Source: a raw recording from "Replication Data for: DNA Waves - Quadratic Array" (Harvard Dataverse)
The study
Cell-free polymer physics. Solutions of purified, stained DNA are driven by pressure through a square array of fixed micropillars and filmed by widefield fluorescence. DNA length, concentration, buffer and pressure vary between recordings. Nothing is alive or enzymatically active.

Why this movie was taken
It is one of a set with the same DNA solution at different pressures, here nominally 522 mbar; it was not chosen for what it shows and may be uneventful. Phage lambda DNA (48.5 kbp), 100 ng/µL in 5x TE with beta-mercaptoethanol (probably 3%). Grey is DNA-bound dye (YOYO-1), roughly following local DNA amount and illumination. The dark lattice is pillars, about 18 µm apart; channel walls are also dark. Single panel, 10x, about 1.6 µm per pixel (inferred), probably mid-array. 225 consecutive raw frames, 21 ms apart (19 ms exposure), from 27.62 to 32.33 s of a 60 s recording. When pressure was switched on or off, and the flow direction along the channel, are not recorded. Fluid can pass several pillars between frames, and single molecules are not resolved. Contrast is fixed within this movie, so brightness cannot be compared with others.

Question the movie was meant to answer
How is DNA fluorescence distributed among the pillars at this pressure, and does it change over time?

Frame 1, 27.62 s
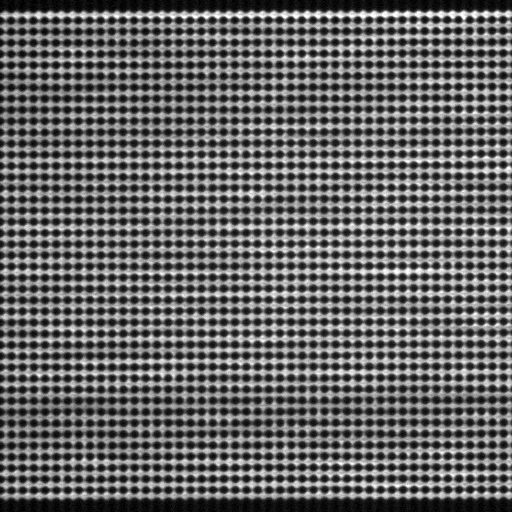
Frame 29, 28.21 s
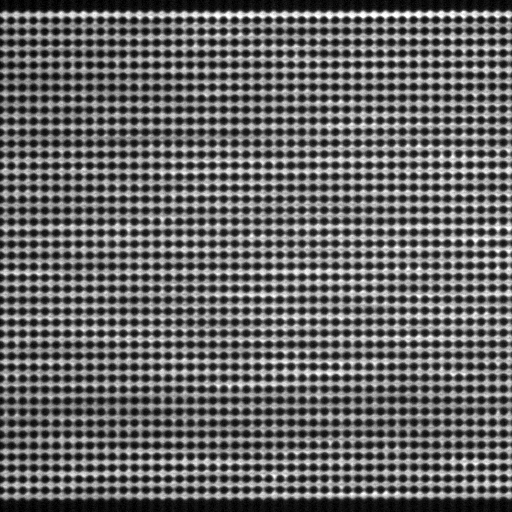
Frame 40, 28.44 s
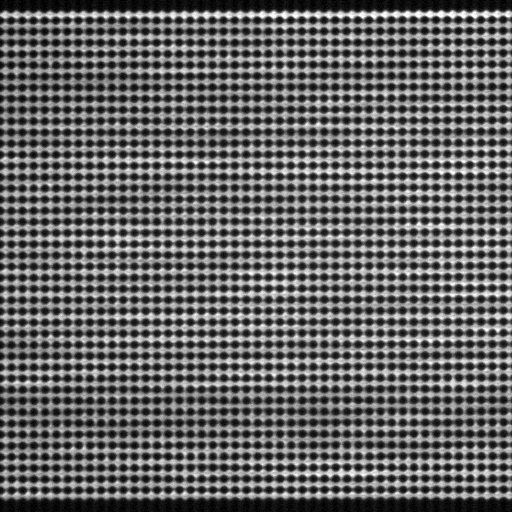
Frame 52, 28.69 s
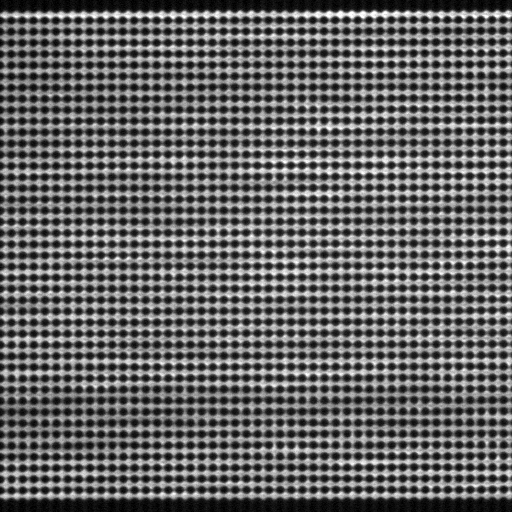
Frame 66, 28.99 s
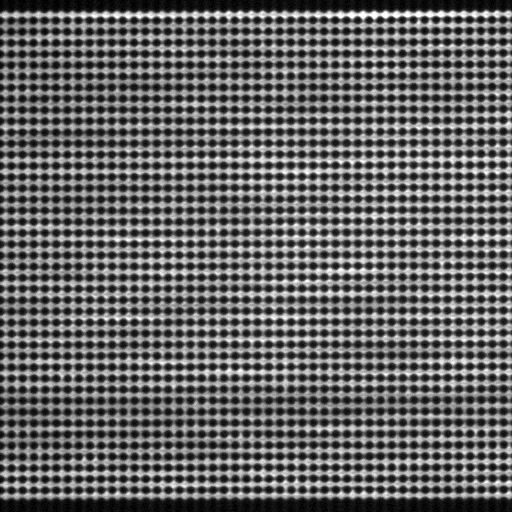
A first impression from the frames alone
Regular waves of DNA filling and emptying step from gap to gap against the flow. Seen, from frame-to-frame tracking in the notes: gap DNA swings by roughly 40% about three times a second, crests lie five to six pillars apart, and the crests step upstream at about 0.2 to 0.4 mm/s while lane parcels go downstream at 4 to 5 mm/s. Fluid in the lanes was replaced some 25 times and the rhythm continued, so no single passing parcel carries it. Known: gap vortices in similar square arrays collect and shed DNA [PMC10893274]. A coherent train of such gaps with upstream phase is not explained by the background. Inference: each gap may be a relaxation oscillator that loads DNA and then bursts, with stretched coils or pressure passing a delay to the next gap upstream. The period is about a fifth of the 1.4 s reported relaxation time but some 70 pillar transits, so neither full recoil nor passage past a post obviously sets the clock. The still sheets show patchy gap filling but cannot show the direction by themselves.

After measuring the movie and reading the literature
DNA-filled lanes pulse alternately, in waves stepping upstream
In three of five recordings, those at the higher pressures, DNA solution flowing through a grid of tiny posts brightened the two sides of each gap alternately, neighbouring lanes did so in opposite step, and the pattern moved slowly against a flow about ten times faster.

Two limits come first. The source paper could not be read, and these movies contain no tracer, reversed flow, faster frames or inelastic control, so the mechanism is untested.

DNA in the gaps between successive pillars really does brighten and dim in travelling waves whose crests step upstream. Gap intensity has a spectral peak near 3-4 Hz and 5-6 pillars, 24 times its downstream mirror, mainly in the lowest quarter of the channel and below the upper wall. Regressing out neighbouring-lane light leaves 95% of the variance and the peak.

The obvious trap is a wagon-wheel illusion, since lane fluid moves about six pillars per frame. Across 422, 522 and 622 mbar the lane shift goes from 4 to 7 pillars per frame while the gap wavelength stays near 6, and exposure blur would nearly erase a 46 Hz fundamental. A faster recording would be the direct test.

The reader's rhythm is a second harmonic. Comparing the two halves of each gap reveals a fundamental at 1.6-1.9 Hz and about 12 pillars. DNA enters from one lane, then the other, so the gap fills twice per cycle. Adjacent rows are in antiphase in 39 of 40 pairs in the main movie, 30 of them strongly coherent; 25 of 41 rows are clearly upstream-dominated.

The wave appears in 3 of 5 movies, those at 422, 522 and 622 mbar. It is absent at 66 mbar, and at 222 mbar no row is upstream-dominated, though a weak antiphase tendency may be a precursor. Its extent is patchier at 522 than at 422 mbar, against a simple pressure trend. Frequency rises about 15% while lane speed rises about 75%, so flow transit alone does not set the clock.

The relaxation-oscillator reading is not supported. Gap halves show no slow-fill, fast-empty shape, and no active row shows it for the whole gap. Amplitude packets drift downstream in 56 of 56 active rows, whereas synthetic waves without packet motion split about evenly. Packet speed is unsettled. So phase moves upstream, but a signal handed from gap to gap upstream is not what the data favour. A coupled elastic instability of gap vortex pairs fits better, by inference from companion papers.

Nearest known is PMC10893274, which reports accumulation and shedding in both vortices of each gap. New, unless the unread source shows it, are the antiphase rows, the second harmonic and the opposed phase and packet motion. Widefield projection and a 4.7 s excerpt of about eight cycles limit what can be said about depth and persistence, but would not create the pattern.

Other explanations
1. Wagon-wheel aliasing (lanes move about 6 pillars per frame, close to the gap wavelength). Under 5%. Against: lane shift 4.0, 6.0, 7.1 pillars per frame while gap wavelength stays 5.8, 6.1, 6.1; a 19 ms exposure passes only 14% of a 46 Hz signal, so the fundamental's rms of 0.115 would need 0.81 unblurred, above the sinusoid limit of 0.71; packets are far slower than lane flow. For: the harmonic alone would need 0.53, not impossible, and a direct test by faster frames cannot be run.
2. Lane light spreading into gaps: under 5% as the whole effect (95% of variance kept), but lane edges bulging into the gap surely contribute; at 10x this and true vortex filling are not separable.
3. The reader's relaxation oscillator handing a signal upstream: about 10-15%. Against: rows where a gap half falls faster than it rises are 4/11 (top) and 6/11 (bottom), i.e. no asymmetry; the whole gap does so in 0 of 56 active rows over three movies, the opposite of slow load and fast burst; packets go downstream. For: published accumulation and shedding cycles, and blur may soften bursts.
4. Pump, lamp or stage oscillation: under 2%; not compatible with antiphase rows and row-limited travelling waves.
5. Display gamma or contrast: rejected; upstream excess persists with or without gamma removal (13, 10, 12 with gamma).

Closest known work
Nearest: PMC10893274 (opened), same group. Same: DNA accumulating and shedding periodically in each of two vortices in quadratic-array gaps, left-right switching, threshold growth with flow, spectra with wavelengths within about 300 um along and 150 um across flow at 2x. Differs: no direction-resolved space-time spectrum of gaps; the described coupling along flow (sparse array) is a downstream cascade; counter-propagating waves are only speculated on. It cites an elastic wave propagating upstream from a cylinder (Qin et al.; not opened). Left as new, if the source does not show it: antiphase of adjacent rows, gap filling as second harmonic, upstream phase with downstream packets.
PMC10603618 (opened): triangular pillars, vortex pairs, about 1 Hz peak; no upstream or antiphase report in passages read.
PMC6368571 (passages opened): transverse elastic waves between two obstacles, no lattice.
PMC9852286 (abstract only): elastic waves in channel flow.
A further search found nothing closer.

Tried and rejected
Tested and rejected as the cause: aliasing, lane leakage, duplicate frames, global flicker, display gamma. Looked for and not found: load-and-burst waveform. Automatic 222 mbar peaks near 0.9 Hz have mirror ratios of 0.6 or less and are not the wave. Packet drift against synthetic nulls: passed, but no speed adopted because two estimates disagree. The first draft's 'locking 0.81' was for pooled active rows only; per row over the whole main field the median is 0.57.
Raw-data handling: frames here are consecutive and unaveraged at 222-622 mbar; the 66 mbar movie is pair-averaged at 42 ms, which still resolves 2 Hz but weakens that comparison at higher frequencies. Widefield projection over depth cannot create travelling antiphase rows but hides whether they are vortices or lane edges. The 4.7 s excerpt covers only about 8 fundamental cycles, so persistence over the 60 s recording is unknown.

